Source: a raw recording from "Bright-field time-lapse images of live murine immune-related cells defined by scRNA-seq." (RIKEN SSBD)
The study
The depositors filmed single live mouse cells in bright field, then isolated each with an automated cell picker and profiled it by single-cell RNA sequencing, which gave the cell its type. One set covers three cell lines (T cell, leukemia, hematopoietic progenitor), the other primary blood mononuclear cells (CD4+ T, CD8+ T and B cells).

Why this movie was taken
It is one of many single-cell recordings pairing label-free images with a sequencing-defined type; it was not chosen for any event. The central cell was typed as the hematopoietic progenitor line; the lines were apparently imaged as a mixture (inferred from the file name). No treatment, stimulus or control is recorded; medium, temperature and substrate are unknown. Greyscale transmitted light, inverted Nikon Ti2-E, 20x objective, one focal plane; brightness is optical contrast and depends on focus, not a reporter. 30 frames, 1 min apart, 0 to 29 min. The field is a 32 x 32 µm crop, enlarged 4x (0.08 µm per pixel as shown; original 0.32 µm), with fixed contrast and no frame averaging. The crop appears re-centred on the cell, so travel cannot be measured and surrounding objects may shift. Any other cell in view is of unknown type.

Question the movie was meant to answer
What do the shape, outline and internal texture of a live cell of this type look like in bright field, and do they change over 29 min?

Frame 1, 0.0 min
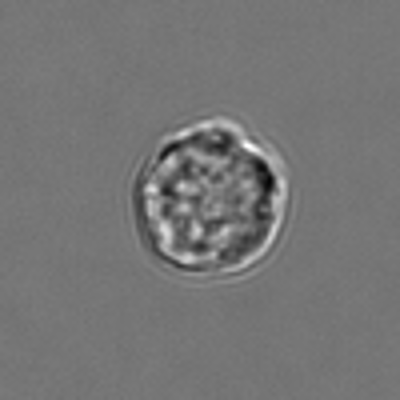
The cell is a mouse hematopoietic progenitor, an immature blood-forming cell of a line that normally grows loosely attached or in suspension. A contractile cortex of actin and myosin under its plasma membrane holds such a cell nearly round against internal pressure. Where the cortex weakens or detaches, or where actin polymerises locally, the surface can bulge. In progenitors generally, a large nucleus fills most of the cell, leaving a thin rim of cytoplasm with mitochondria, vesicles and some granules. No stimulus is recorded, so the movie probes resting behaviour: how stable the outline and internal texture are over 29 min, in a cell whose identity comes from its RNA.

At the start the cell is alone, about 12 µm across and rounded, with a continuous, sharp boundary that suggests an intact membrane. The cortex is not uniform: one side carries a low, broad protrusion ending in a shallow notch, which could be a bleb or a small actin-driven ruffle; one frame cannot separate them. The interior is coarsely mottled, with finer, flatter texture near the centre that is possibly nucleus and stronger granularity toward the periphery, probably organelles. Without a label, and with contrast dependent on focus, no nuclear border can be assigned. Nothing here indicates division or death.

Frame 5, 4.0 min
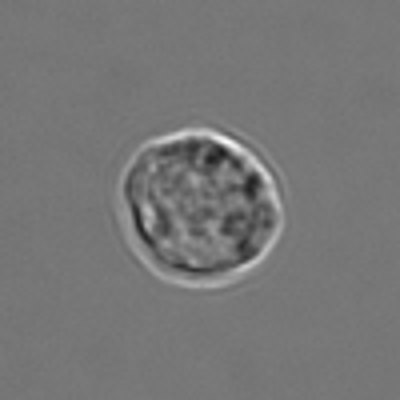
The progenitor is remodelling its cortex within minutes, raising and losing surface protrusions while staying close to round. The low bulge sharpened by 1 min into a pointed tip roughly 2 µm high with a concave flank, shrank to a slight peak by 2 min, and was gone from the outline by 3 min. A pressure-driven bleb is usually smoothly domed, so the point favours a small actin-based protrusion or a ruffle seen edge-on, probably lost as its actin disassembled and cortical tension pulled the membrane back. Rotation carrying it out of profile remains possible.

By 4 min the cell is rounded but faintly angular, with a new blunt corner on another flank, so cortical tension is probably still uneven. The internal mottling rearranges every minute and now looks finer centrally; organelle movement, cell rolling and focus drift could all contribute. The boundary stays continuous, with no sign of lysis or division.

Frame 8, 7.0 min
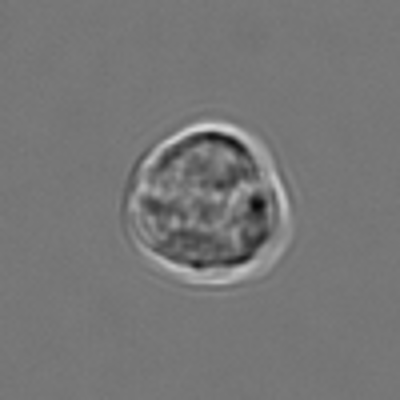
The progenitor keeps reshaping its cortex, but now over whole flanks rather than through one small protrusion. By 5 min two sides had flattened, meeting the rounder ones at blunt corners. By 6 min the cell carried a low apex with a small step beside it, and by 7 min this had smoothed into a broad dome, leaving a rounded triangle. No neighbour presses on the cell, so the flattening probably reflects uneven actomyosin tension, with stiffer stretches pulled straight and softer ones bulging. Because the pattern changes every minute, rolling of an irregular cell could produce part of it. The width stays near 12 µm, giving no sign of marked swelling or sustained spreading.

Inside, a compact dense spot now lies near one flank beside a curved line. It could be a granule, a vesicle or a fold of the surface seen through the cell. It is not distinct at 6 min, so movement into focus is as likely as new formation.

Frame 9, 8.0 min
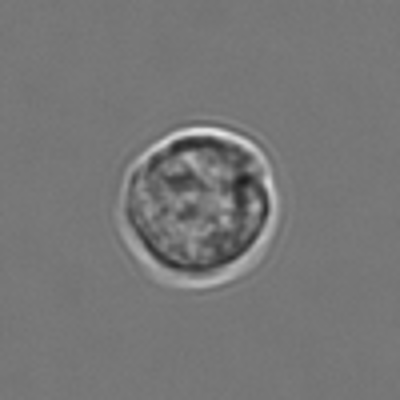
The progenitor has relaxed back toward a round shape within a minute, so the uneven cortical tension proposed for the rounded triangle was short-lived. By 8 min the broad dome has sunk into the general curve and the lower flanks form one smooth arc. Only a slightly straightened upper flank and a blunt corner remain. Contractile tension evening out around the cortex would do this, although an irregular cell rolling to a new view could look similar. Width stays near 12 µm, so a large volume change is unlikely.

The isolated dense spot is no longer seen. In the same region, a dark curved band now runs inward from a small notch in the outline and sets off a paler, shallow lobe. That continuity with the surface makes a membrane fold or the base of a low bulge more likely than a lone granule, though the two features may not be the same structure. The rest of the mottling has rearranged again, and the boundary is intact.

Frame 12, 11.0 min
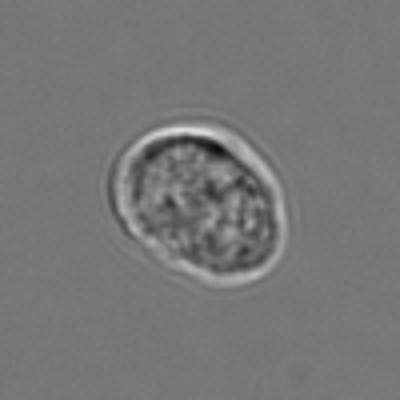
The progenitor has broken its near-round symmetry and elongated, mostly in the last minute. The rounding at 8 min was brief: straight flanks and blunt corners were back by 9 min, and at 10 min the cell was still about as wide as long. By 11 min it measures roughly 14 by 10.5 µm, with two long, flattened flanks. Its projected area is almost unchanged, so redistribution of contents fits better than swelling. Probably actomyosin tightened along the flanks while the ends yielded or pushed out, as when blood-forming cells begin to polarise. An elongated cell tipping onto its side could look the same.

One flank is slightly indented, but without a matching furrow opposite there is no evidence of division. The dark inward band was lost by 9 min, and a curved double contour ran inside the same flank at 10 min, consistent with a changing surface fold. Granularity now looks coarser toward one end, possibly organelles gathering there, although focus could contribute.

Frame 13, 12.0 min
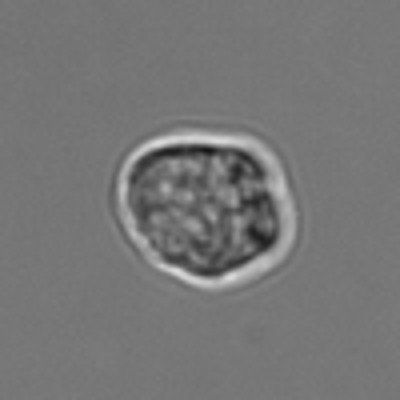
The progenitor is still elongated a minute later, though broader, so this long shape lasts at least two frames. By 12 min it measures about 14 by 11.5 µm: it has kept its length and gained width, and its long axis has turned by roughly 20 degrees. The former rounded end has been recast: a low apex stands between two shallow concave stretches, one close to the earlier indentation and one new, while the neighbouring flank has filled out. Probably local cortical contraction drew these stretches in while cytoplasm moved into softer parts of the surface, though rolling could give a similar outline. Two minutes of elongation on a turning axis neither establishes nor excludes the start of polarity. The concavities lie side by side around one apex, not opposite each other across the cell, so they do not form a division furrow.

Coarse, dense texture remains on roughly the same side, making uneven organelle placement somewhat more plausible. Dense bands there reach inward from the flank, however, so surface folds may contribute, as may focus. The boundary remains continuous, with no sign of lysis.

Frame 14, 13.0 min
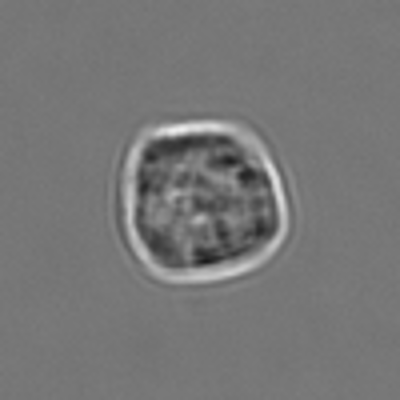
The progenitor now gives up its elongation and pulls its surface smooth, erasing the apex and both concave stretches within a minute. By 13 min every flank is convex or nearly straight, meeting at four blunt corners, and the cell is nearly as long as it is wide, about 12.5 µm. Its projected area is unchanged, so its contents were redistributed. Probably the locally contracted cortex relaxed and internal pressure pushed the indented membrane back out, while tension stayed uneven enough to keep the flanks flat. Rolling could also have shortened the profile and hidden the indentations. Their loss confirms that they were not the start of a lasting constriction.

Inside, dense patches now lie beneath several flanks, not mainly along one side, and the bands reaching inward from that flank are no longer distinct. This weakens the earlier suggestion of organelles gathered at one end; folds, rolling or a focus change fit at least as well. Two compact dense spots persist near the same flank, but cannot be matched with certainty to those a minute ago. The boundary remains continuous.

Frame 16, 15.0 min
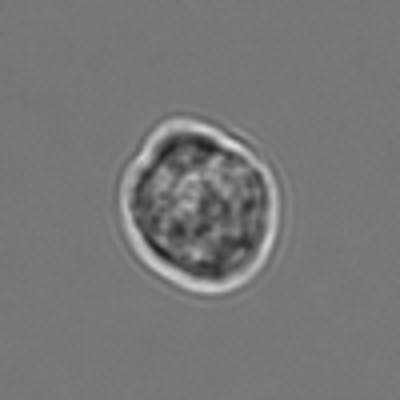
The progenitor has drawn its surface in again and now bears a broad, rounded lobe at one end. At 14 min the smooth, blunt-cornered outline had already gained a sharper corner with a blurred edge and a small step on a nearby flank. By 15 min a dome stands between a distinct notch and a longer, shallow concavity, and the cell measures about 13 by 11.5 µm. Probably contracted cortex on either side squeezed cytoplasm into a softer patch. The smooth dome suits pressure-driven bulging better than the pointed tip at 1 min did, but a slow actin-based protrusion or rolling could look similar. The two indentations are unequal and flank one end, so they do not suggest a division furrow.

The two dense spots of 13 min can no longer be followed. Internal texture turned finer at 14 min, then coarser again, with no lasting organelle pattern; focus could explain this. The boundary stays continuous.

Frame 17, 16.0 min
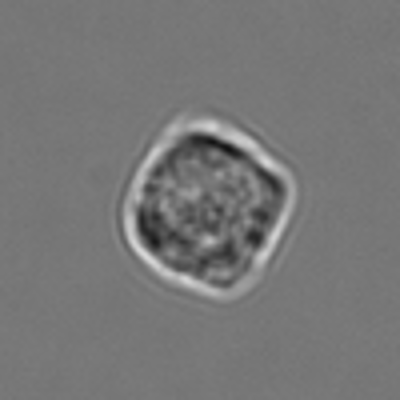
The progenitor has flattened its domed lobe into a broad corner within a minute and pushed out a blunt corner on the neighbouring flank. By 16 min the dome's height above the average radius has roughly halved, from about 0.8 to 0.4 µm, and the notch beside it has given way to a nearly straight flank. The shallow concavity on its other side persists and now leads into the new corner, and the opposite end has narrowed to a corner too. The cell is again a rounded quadrilateral, about 12 to 13 µm across, so its contents were probably redistributed without much volume change. In other cells, blebs commonly expand in 10 to 30 s and retract over 1 to 2 min as a reformed cortex contracts [PMC4632591]; the dome's partial sinking fits that but does not prove it, and rolling remains possible. A blurred edge beside the former dome may be membrane lying outside the focal plane.

Inside, fine texture occupies the centre and coarse, dense patches lie toward the rim, including two compact spots near the new corner. This suits a large nucleus ringed by organelles, but focus may contribute and the spots cannot be matched to those at 13 min.

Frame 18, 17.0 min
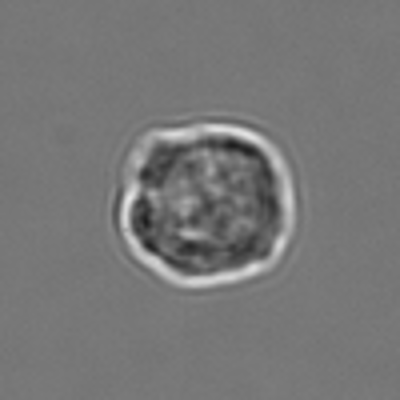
The progenitor has absorbed the sharpest corners of 16 min into smooth arcs and now carries a low, broad corner on the roughly opposite side from the blunt one. The new corner stands between a shallow concavity and a small notch, and its blurred edge suggests membrane sloping out of focus. Probably cortical tension relaxed on one flank while local contraction, or a slow actin-based protrusion, shaped the other. The previous frame also had a blurred edge nearby, so part of the change may be the same feature turned by rolling. The cell now measures about 13 by 12.5 µm, and its projected area has grown by about a tenth since 15 min. That could be a brief flattening against the substrate or a broader face tipped into view; the image does not report height, so true swelling is not shown. There is no opposed furrow and the boundary is intact.

Inside, a finer, paler central region now has a curved edge against dense material filling the corner and lining much of the rim. This modestly strengthens the reading of a large nucleus ringed by organelle-rich cytoplasm, although focus could sharpen the contrast. The two compact spots are no longer distinct at their flank, so they mark no stable structure there.

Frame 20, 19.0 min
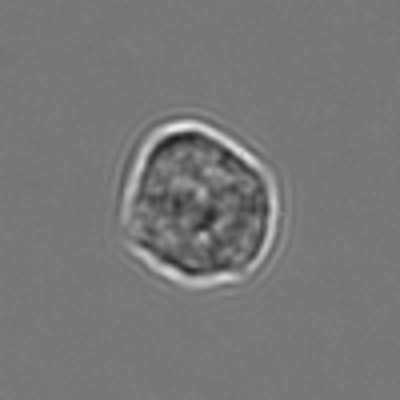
The progenitor elongated again at 18 min and lost most of that shape within a minute, so its asymmetry still does not settle into a lasting polarity. At 18 min it was an oval of roughly 13.5 by 11 µm with one pointed end, while the opposite end kept small notches. By 19 min the point is gone and the cell is a compact polygon with a long, straight flank beside it, slightly longer in a nearly perpendicular direction. Probably actomyosin contraction shifted between stretches of cortex, pushing cytoplasm into softer ends, but so fast an axis change also suits an irregular cell rolling.

At a new corner the rim fades, probably where thin or sloping membrane leaves focus; no escaping contents suggest rupture. The projected area is about an eighth smaller than at 17 min, back to what it was at 15 min, so the earlier broadening was reversible. Rounding up in height or rolling could explain it without volume loss.

Dense patches now lie near the centre and the curved edge seen at 17 min is gone, which weakens the reading of it as a nuclear border.

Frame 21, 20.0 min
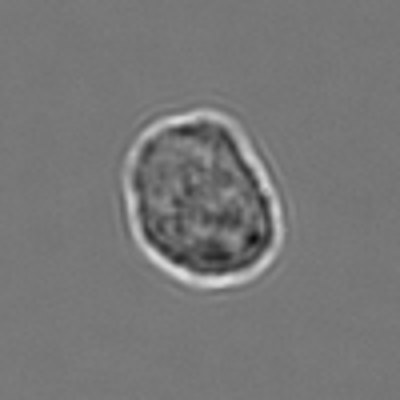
The progenitor has elongated a third time and sealed its outline into a smooth, continuous contour. By 20 min it is about 14 by 11.5 µm, with a narrower end, a broad rounded end and one long, nearly straight flank. Probably tension along that flank held it flat while cytoplasm filled the softer broad end. The flank resembles the straight one at 19 min but lies at a steeper angle, so the whole cell may also have turned or rolled.

The rim that faded at one corner is complete again and the notches nearby are gone, which supports membrane out of focus rather than rupture. Only a slight step remains at the narrow end.

Inside, the central dense patches have given way to finer texture, while a compact dense spot and a flat dense patch lie near the broad end, bordered by a thin contour parallel to the rim. These could be organelles or a surface fold; earlier ones lasted too briefly to call this lasting polarity.

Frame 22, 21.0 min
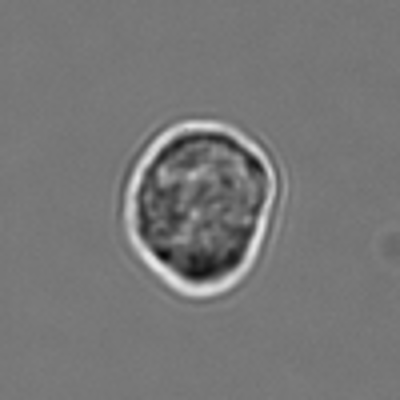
The progenitor has stayed elongated for a second minute, but its long axis has swung by about 40 degrees. By 21 min it is about 14 by 12 µm: one end tapers between two straightened flanks, the other is a wide arc, and a blunt corner stands above a shallow concavity. This outline closely matches that of 20 min turned by the same angle, with the narrow end becoming the corner, the straight flank the concave one and the broad end the tapered one. Turning of a loosely attached cell, with some contraction sharpening the broad end and drawing in the flank, therefore fits at least as well as cytoplasm being driven from one end to the other. The fine internal texture cannot be matched at that angle, so tilt or reshaping must also contribute. The concavity has no opposing partner, so it gives no sign of division.

Dense material now packs the tapered end. The broad end that may have become it held a dense spot and patch a minute ago, so this material could have been carried round. The rim's contrast also rose sharply in this minute, so focus may have darkened it, and it is weak evidence for a nucleus ringed by organelles. The thin contour parallel to the rim is gone, which suits a transient surface fold or a focus change. The boundary remains continuous.

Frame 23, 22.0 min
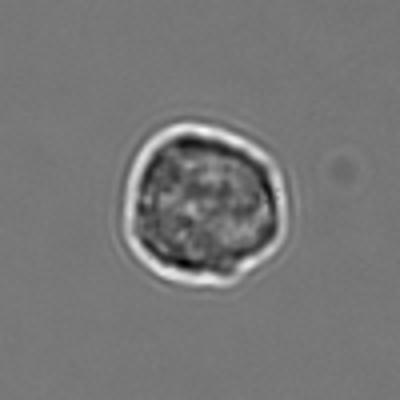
The progenitor has given up its elongation after about two minutes and become compact again, about 13 µm in each direction, so this axis too was transient. The tapered end has been pulled in and flattened, the concave flank has filled out, and the cell has widened on that side. Probably tension rose around the tapered end and pushed cytoplasm sideways into the yielding flank, although rolling to another view could also shorten the profile.

The flattened end now carries a low bulge, roughly 2 µm wide, beside a sharp notch. A small bleb or a surface ruffle would fit; one frame cannot separate them. The notch has no partner opposite, so division is not indicated.

Dense material no longer packs the tapered end, which argues against organelles held there. The dark layer now following much of the rim lies about 1 µm inside a strongly bright edge and has deepened as that edge brightened, so it is most simply the paired fringe of a slightly defocused boundary, not organelles spread around the periphery. One dense patch near the bulge may be cell content. The boundary remains continuous.

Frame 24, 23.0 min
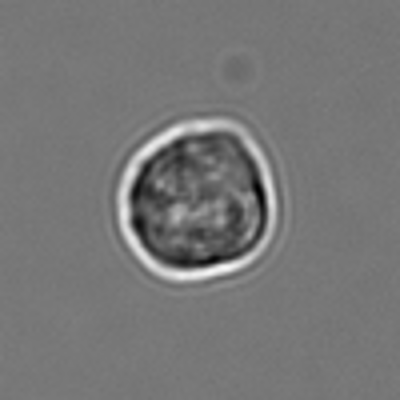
The progenitor has withdrawn the low bulge and closed the notch beside it within a minute, replacing them with a smooth, broad arc. Such a short life fits a small bleb pulled back by reassembling actomyosin, or a ruffle losing its actin. Rolling could also have carried it out of profile.

Meanwhile the cell has raised a blunt corner on the roughly opposite side, between two straightened flanks, so cortical tension has become uneven elsewhere instead of disappearing. The cell stays compact, about 12.5 by 13 µm, and its slightly smaller profile is too little to show volume loss. With the notch gone and no furrow, nothing suggests division.

The dark edge fringe is thinner at the new corner, which suits membrane sloping out of the focal plane there and says little about organelles. A pale curved contour now runs parallel to one flank, beside a dense patch; a shorter pale streak lay near that flank a minute ago. It could be a surface fold or part of a nuclear border, but earlier contours vanished quickly and focus may contribute.

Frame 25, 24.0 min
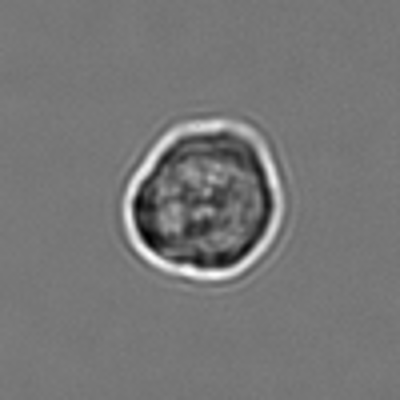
The progenitor has broadened the blunt corner of 23 min into a flat-topped lobe instead of withdrawing it, while drawing in the flank beside it. That flank is now shallowly concave, and a small step has appeared at the far end of the cell, next to a newly straightened flank. Probably actomyosin tightened along the concave stretch and cytoplasm spread into the softer end, although rolling could turn the corner into this broader profile. The cell remains about 13 µm in each direction, so its contents were more likely redistributed than lost or gained. The concavity and the step are unequal and do not form a division furrow.

Inside, the pale contour beside the former flank is gone, and layered dense and pale arcs now follow the rim beneath the lobe. A surface fold, or optical fringes from a sloping edge, fits this shift better than a fixed nuclear border, though rolling or a focus change could produce it. The dark band along the far rim deepens with the bright edge beside it, so it cannot be read as organelles gathering. The boundary stays continuous.

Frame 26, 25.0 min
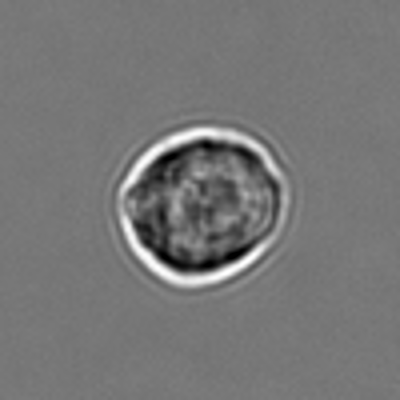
The progenitor has absorbed the flat-topped lobe of 24 min into a smooth arc and filled out the concave flank beside it, while pushing out low caps at two roughly opposite ends. It is now slightly lemon-shaped, about 13.5 by 12.5 µm. Probably tension rose across the two broad flanks and pressed cytoplasm toward softer ends, although rolling could give the same view. Each cap has a fainter rim than the flanks, which suits thin or sloping membrane leaving focus, and nothing escapes to suggest rupture. One cap sits beside a shallow concavity, but the middle of the cell is broad, so there is no division furrow.

Inside, the layered arcs beneath the former lobe are gone and a thin contour now runs parallel to the rim of the cap with the concavity. Such contours accompany changing bulges, so they probably belong to the surface, as a fold or cortex beneath raised membrane, or are optical fringes from a sloping edge, rather than a nuclear border. The dark bands along both broad flanks lie where the rim is brightest, so they too are probably edge fringes more than organelles.

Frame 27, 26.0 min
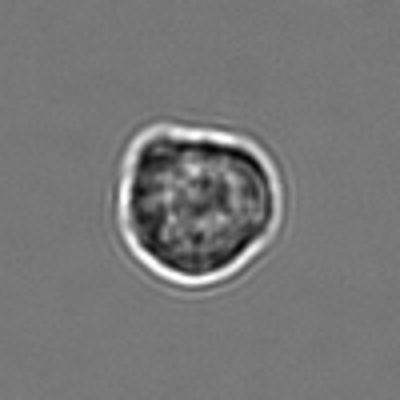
The progenitor has truly reshaped its surface in this minute, flattening one broad flank and pushing out a rounded corner while its interior stays largely in place. Much of the central mottling matches that of 25 min with at most a slight turn, far better than in other successive frames, so the cell can hardly have rolled. The lemon shape is lost: the cap nearest the corner has merged into a long, nearly straight side, while the opposite cap has shortened into a smooth arc. Its earlier concavity has filled, and a shallow one now marks the arc's other end. The cell is about 13 µm in each direction, so large volume change is unlikely. Probably tension rose along the flattened flank, whose rim is slightly beaded, and cytoplasm moved into the softer corner. No paired furrow suggests division.

The thin contour beneath the shortened cap persists with the mottling and now follows more of the rim, unlike earlier contours that vanished within a minute. Its survival as the cap changed modestly weakens a tie to one brief bulge, but cortex, a fold or an optical fringe remain possible. The retained mottling shows that internal structures can hold their arrangement for a minute.

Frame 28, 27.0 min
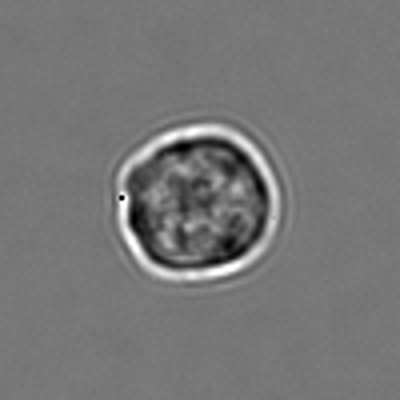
The progenitor has rounded up again within a minute, taking in the corner of 26 min and bowing its flattened flank outward. The shallow concavity on the other side has filled too, leaving most of the outline a smooth arc about 12.5 to 13 µm across. Probably actomyosin tension evened out over most of the cortex, although rolling could contribute, because the mottling of 26 min can no longer be matched. Tension stayed uneven at one end, where a low, blunt bulge now stands beside a slightly concave flank. The cytoplasm in that bulge is flatter in texture, which would suit a shallow bleb filled with organelle-poor cytoplasm. Its dark edge fringe is also weak, however, so sloping membrane out of focus could look the same.

The contour beneath the former cap is gone and another lies under a different, smoothly rounded flank, which again argues against a fixed nuclear border. The isolated black point on the brightest part of the rim is probably a saturated-pixel artefact, not a pore or granule. The boundary is continuous, with no furrow.

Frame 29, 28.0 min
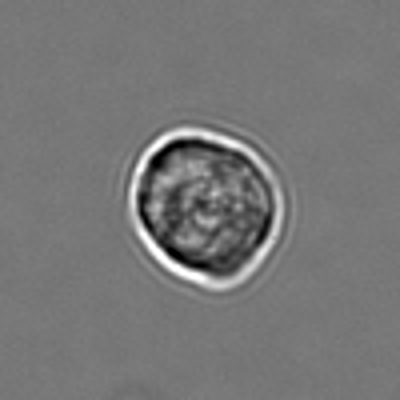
The progenitor carries its blunt corner at a different place, and the movie cannot settle whether the cell turned or rebuilt its cortex. The low bulge of 27 min is gone from its place, and a similar blunt corner stands about a third of a turn around the rim, also beside a shallow concavity and with flat-textured cytoplasm. The edge pattern, including the thin contour beneath the rim, resembles that of 27 min turned by this angle, as one bulge carried round by passive rotation would produce. The overall outline, however, matches no better than unrelated outlines of this cell do, and the central mottling, now finer, matches at no angle. A simple turn in the plane should have kept it. Withdrawal of one bulge and a fresh protrusion elsewhere, or rolling that brings a new face into view, therefore remains as likely.

The cell is slightly longer, roughly 13 by 12 µm, and the corner is more pronounced than the bulge was, so some reshaping, tilt or focus change is needed in either case. The black point has vanished, supporting an artefact. The boundary is intact, with no furrow.

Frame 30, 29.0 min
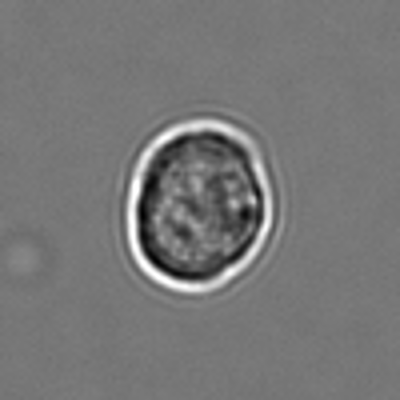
The progenitor ends the movie elongating again while keeping its membrane continuous. In a minute it goes from roughly 13 by 12 µm to an oval of about 14 by 11.5 µm, with its long axis turned by about 45 degrees. The pronounced corner of 28 min is no longer distinct; a broad, rounded end lies there, and a blunt corner stands on one long flank between two shallow concave stretches. Probably contraction beside that corner narrowed the cell and moved cytoplasm toward both ends. The general oval would also fit a turn by that angle, but the interior does not match and the corner holds a compact dense spot beside paler ones, so tilt or reshaping is needed as well. The spots could be granules, vesicles or a surface fold. The concavities share one flank, so they form no division furrow.

Over 29 min, the cell's projected area shows no lasting growth or loss while its outline changes every minute without a lasting axis. The reshaping from 25 to 26 min, with the interior in place, supports an active, soft cortex; rolling probably contributes at other times. The bright edge and its dark inner fringe strengthened through the movie, so focus or cell height drifted, and slow trends in texture are not reliable. No nuclear border was established, and no division or lysis was seen.

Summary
This mouse hematopoietic progenitor stays compact while its outline changes every minute. In such cells, actin and myosin beneath the membrane generally balance internal pressure, and uneven tension or local actin growth probably shaped the surface here. A low protrusion at 0 min became pointed at 1 min and was gone by 3 min. Flanks then flattened and rounded until the cell elongated at 11 min (about 14 by 10.5 µm). It was still long at 12 min (about 14 by 11.5 µm) and compact by 13 min. A dome appeared at 15 min and had sunk to a broad corner by 16 min. The projected area rose by about a tenth from 15 to 17 min and returned by 19 min. Elongation recurred at 18 min, at 20 to 21 min and at 29 min, without a fixed front. Between these episodes the cell rounded up or raised new corners, such as the flat-topped lobe at 24 min. From 25 to 26 min the outline changed while the interior kept its pattern, so that change was true reshaping. Neither division nor lysis was seen.

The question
The movie answers this partly. It clearly shows a nearly round to oval or blunt-cornered cell, roughly 12 to 14 µm long, with a continuous outline apart from a local fading of the rim at 19 min that had recovered by 20 min. The shape does change: compare the protrusion at 0 min, polygons at 13 and 19 min, lobe at 24 min and oval at 29 min. The interior is mottled and usually cannot be matched a minute later; no nuclear border persists. A T-cell-line cell from the same dataset shows a clear ring-like border throughout, so this is not simply a limit of the method. One focal plane cannot separate organelle movement from rolling or focus drift. Of three other cells of this progenitor line, two are also rounded with shifting corners or notches, while one carries lobes and tails; few cells cannot define what is typical.

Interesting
1. The cell elongated repeatedly (11 to 12, 18, 20 to 21 and 29 min) but never stayed clearly elongated beyond about two minutes, and from 20 to 21 min its axis swung by about 40 degrees. This could be polarity that starts but fails to stabilise, or an irregular cell turning or rolling. The shape changes are certain; their cause is not. Faster three-dimensional imaging of labelled actin and myosin, with and without myosin inhibition, would test this.

2. Rotation and reshaping probably both occur. From 25 to 26 min the mottling held still while a flank flattened and a corner rose, which favours reshaping with good confidence. From 20 to 21 min the outline fits a turn, and from 27 to 28 min the edge pattern does, but the interior matches neither, so confidence in rotation is low. Surface-bound beads and an adhesive substrate would separate the two.

3. The dark lining of the rim, nearly complete from 21 min on, is mainly optical. It stays about 1 µm inside the bright edge, deepens as that edge brightens to about twice its early contrast, and surrounds another cell of this line throughout. It therefore does not show organelles spreading outward. Whether focus drifted or the cell became taller is unknown; focal stacks with nuclear and mitochondrial dyes would tell.

